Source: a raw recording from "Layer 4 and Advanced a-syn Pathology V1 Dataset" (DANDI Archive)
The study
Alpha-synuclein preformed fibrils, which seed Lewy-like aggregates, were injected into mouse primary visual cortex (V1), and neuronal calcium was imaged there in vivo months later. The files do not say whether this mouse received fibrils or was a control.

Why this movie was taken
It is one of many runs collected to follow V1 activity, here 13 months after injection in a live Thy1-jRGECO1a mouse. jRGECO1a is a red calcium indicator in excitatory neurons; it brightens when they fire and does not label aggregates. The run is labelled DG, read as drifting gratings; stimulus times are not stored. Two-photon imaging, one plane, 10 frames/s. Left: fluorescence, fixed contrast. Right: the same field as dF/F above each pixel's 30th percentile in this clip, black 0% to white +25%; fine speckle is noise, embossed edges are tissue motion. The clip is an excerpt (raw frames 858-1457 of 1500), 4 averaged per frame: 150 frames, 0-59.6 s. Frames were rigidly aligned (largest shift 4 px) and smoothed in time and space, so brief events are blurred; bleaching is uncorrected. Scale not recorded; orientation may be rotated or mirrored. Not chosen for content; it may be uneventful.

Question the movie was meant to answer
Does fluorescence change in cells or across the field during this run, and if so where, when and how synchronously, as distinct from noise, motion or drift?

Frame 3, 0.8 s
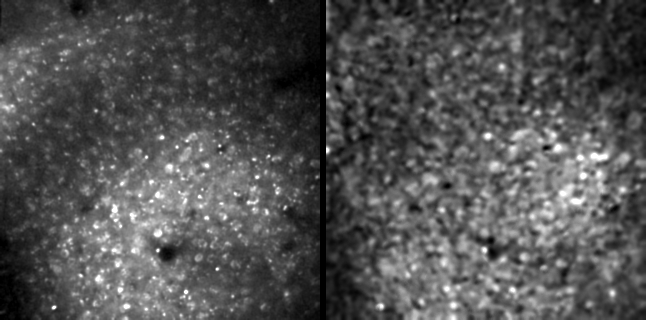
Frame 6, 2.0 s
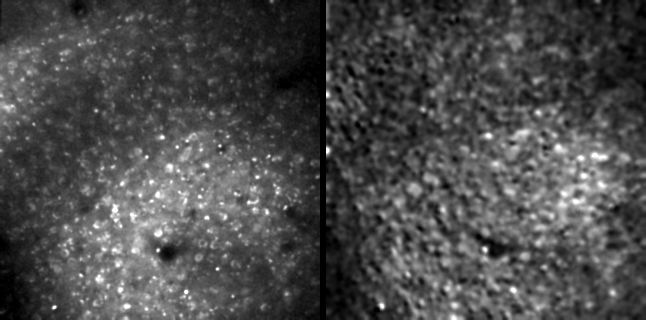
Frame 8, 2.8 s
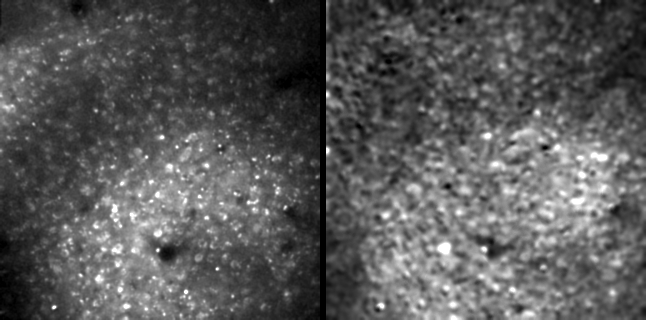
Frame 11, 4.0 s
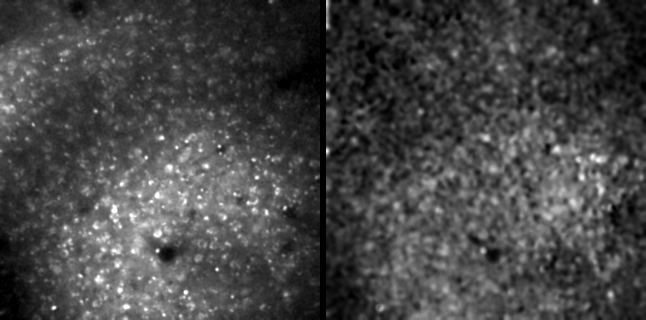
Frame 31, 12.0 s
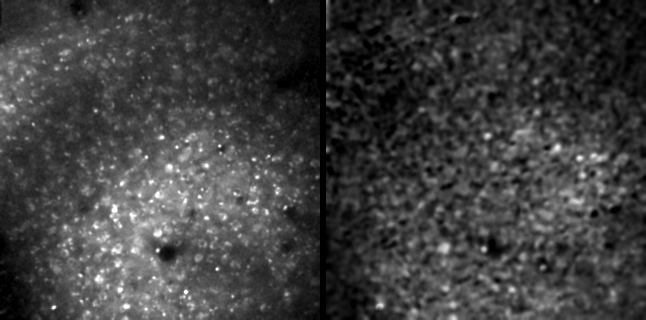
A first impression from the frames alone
One neuron bursts four times with waning amplitude while almost every other soma stays silent. The frames show a compact, filled soma-sized rise at 2.8, 6.8, 12.4 and 15.2 s (about 34, 60, 24 and 18%), with no matching dark partner, then none for over 40 s. Many somata are visible, yet none matches it. Established: V1 excitatory firing is sparse and tuned. Inference: a tuned cell adapting, a change of stimulus or state, or an unusually bursty cell in an otherwise quiet, aged and possibly injected cortex. Smoothing and noise would hide isolated spikes elsewhere, so the silence may be overstated.

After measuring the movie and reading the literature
One V1 neuron fires repeatedly, then pauses
In this one-minute clip of mouse visual cortex, 1 of 286 measured bright spots, a single neuron, lights up four or five times in the first 16 seconds and then stays quiet, which is most simply ordinary sparse firing in a recording where small signals cannot be seen.

The decisive test of cause, alignment to stimulus and behaviour, cannot be run because no times are stored. What can be said is what was seen.

One neuron beside the vessel truly fires: 1 of 286 candidate spots, or 1 of 156 soma-sized ones. After conversion to raw units, neuropil division and detrending it rises 10, 31, 7, 7 and 5% at 2.8, 6.8, 8.8, 12.4 and 15.2 s, then stays within 4% of baseline to the end. Three events are secure; the 8.8 s one is a shoulder and the 15.2 s one marginal. The signal is soma-confined, residual shift never exceeds 0.4 px, and 18 neighbouring spots stay between -4.2 and +2.4% at the largest burst. Averaging and smoothing blur events but could not create this soma-shaped rise. The excerpt limits "then stops" to this clip.

The amplitudes do not simply wane: the second is largest, and clipping underestimates it. The first reader's percentages include slow fading.

"Silent" holds only for large events. Injected bursts of 15% were caught in 284 of 285 spots, 10% in 157, 5% in none. Against a clean 10% threshold, the pixel-wise search found one negative site beside the vessel as well as the one positive cell.

The quietness recurs: 1 of 201 in the other 13-month clip of this mouse, and none of 232, 234 and 267 in three other mice. The same mouse at 12 months, in a different view, has 38 of 181, so the method does find activity. View, depth, state and injection are unmatched, so this difference cannot be assigned to disease.

The simplest account is an excitatory cell caught in a brief active spell. Over the first 18 s it correlates with small whole-field rises (r=0.58, p=0.024), but without its two large events this is not significant (r=0.29, p=0.15), the hit count gives p=0.09, and later field rises leave it silent. Shared drive is thus a suggestion from two events. No locking to an assumed 8 s cycle was found. Tuning, adaptation, arousal and pathology remain untested.

The nearest opened paper describes this mouse line's V1 under gratings, with subsets of cells responding and lysosomal background that degrades signals. It and a study of normal V1 report about half of cells responding over many trials, so low detectability probably adds to sparseness here. Fibril seeding in another cortical area raised activity. No source paper was found. What is left as new is one more example cell: real, and ordinary.

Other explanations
1) Weak detectability makes the rest look silent (likely contributes, about 0.7; compatible with the main explanation): 0/285 injected 5% events recovered; lysosomal jRGECO1a background degrades signals. Against as the whole account: 15% events would have been caught.
2) Adaptation of a tuned cell (about 0.15, a subset of the main explanation): decline from the second event on; against, the smaller first event and no stimulus log.
3) Pathologically bursty cell in a quietened, fibril-injected cortex (about 0.05): injection status and aggregates unknown, no controls identified; the same mouse had 38 active candidates a month earlier in another view.
4) Motion, focus or a passing particle (under 0.03): shift at most 0.4 px, repeated at one soma, neighbours flat or slightly down. Focus was not measured directly.
5) Neuropil leak (under 0.03): field rises reach at most 2.4%; the cell rises 31% after ring division.

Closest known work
Nearest: PMC6181368 (opened), Thy1-jRGECO1a V1 with drifting gratings. Same: indicator, area, stimulus type, subsets of cells respond. Differs: no fibrils, 29 Hz, known stimuli; 52% responsive by a trial-based ANOVA, against 1/286 here by a one-minute 10% threshold, so the fractions are not comparable. Left as new: nothing beyond one more example cell.
PMC7018721 (opened): normal mouse V1; 49% respond to at least one grating direction, 12.5% per direction, 2.5% per natural image. Differs: healthy mice, trial averages. These fractions count against reading 1/286 as simply normal sparseness without low detectability.
PMC8643497 (opened): striatal fibril seeding, 9 months, somatosensory cortex; more and larger responses with whisking and stronger correlations. Differs in area and opposite in direction to a silent field.
PMC5953536 (abstract only): about 0.5% of macaque V1 neurons respond strongly to a natural image.
PMC7616379 (abstract only): most layer 2/3 barrel neurons silent during a task.

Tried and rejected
Motion as the source. Monotonic waning. Locking to an assumed 8 s stimulus cycle: 8 s folding explains 0.33-0.43 of other2, other3 and other4, 0.12 of main, with differing peak phases. Coupling of the smaller events to field rises: not significant once the two large events are dropped. Following the cell into another run failed. Never-clipped pixels only: uninformative, since they exclude the soma core and give 3, 19, 2, 2, 0%. Negative-going events and injected bursts served as controls.

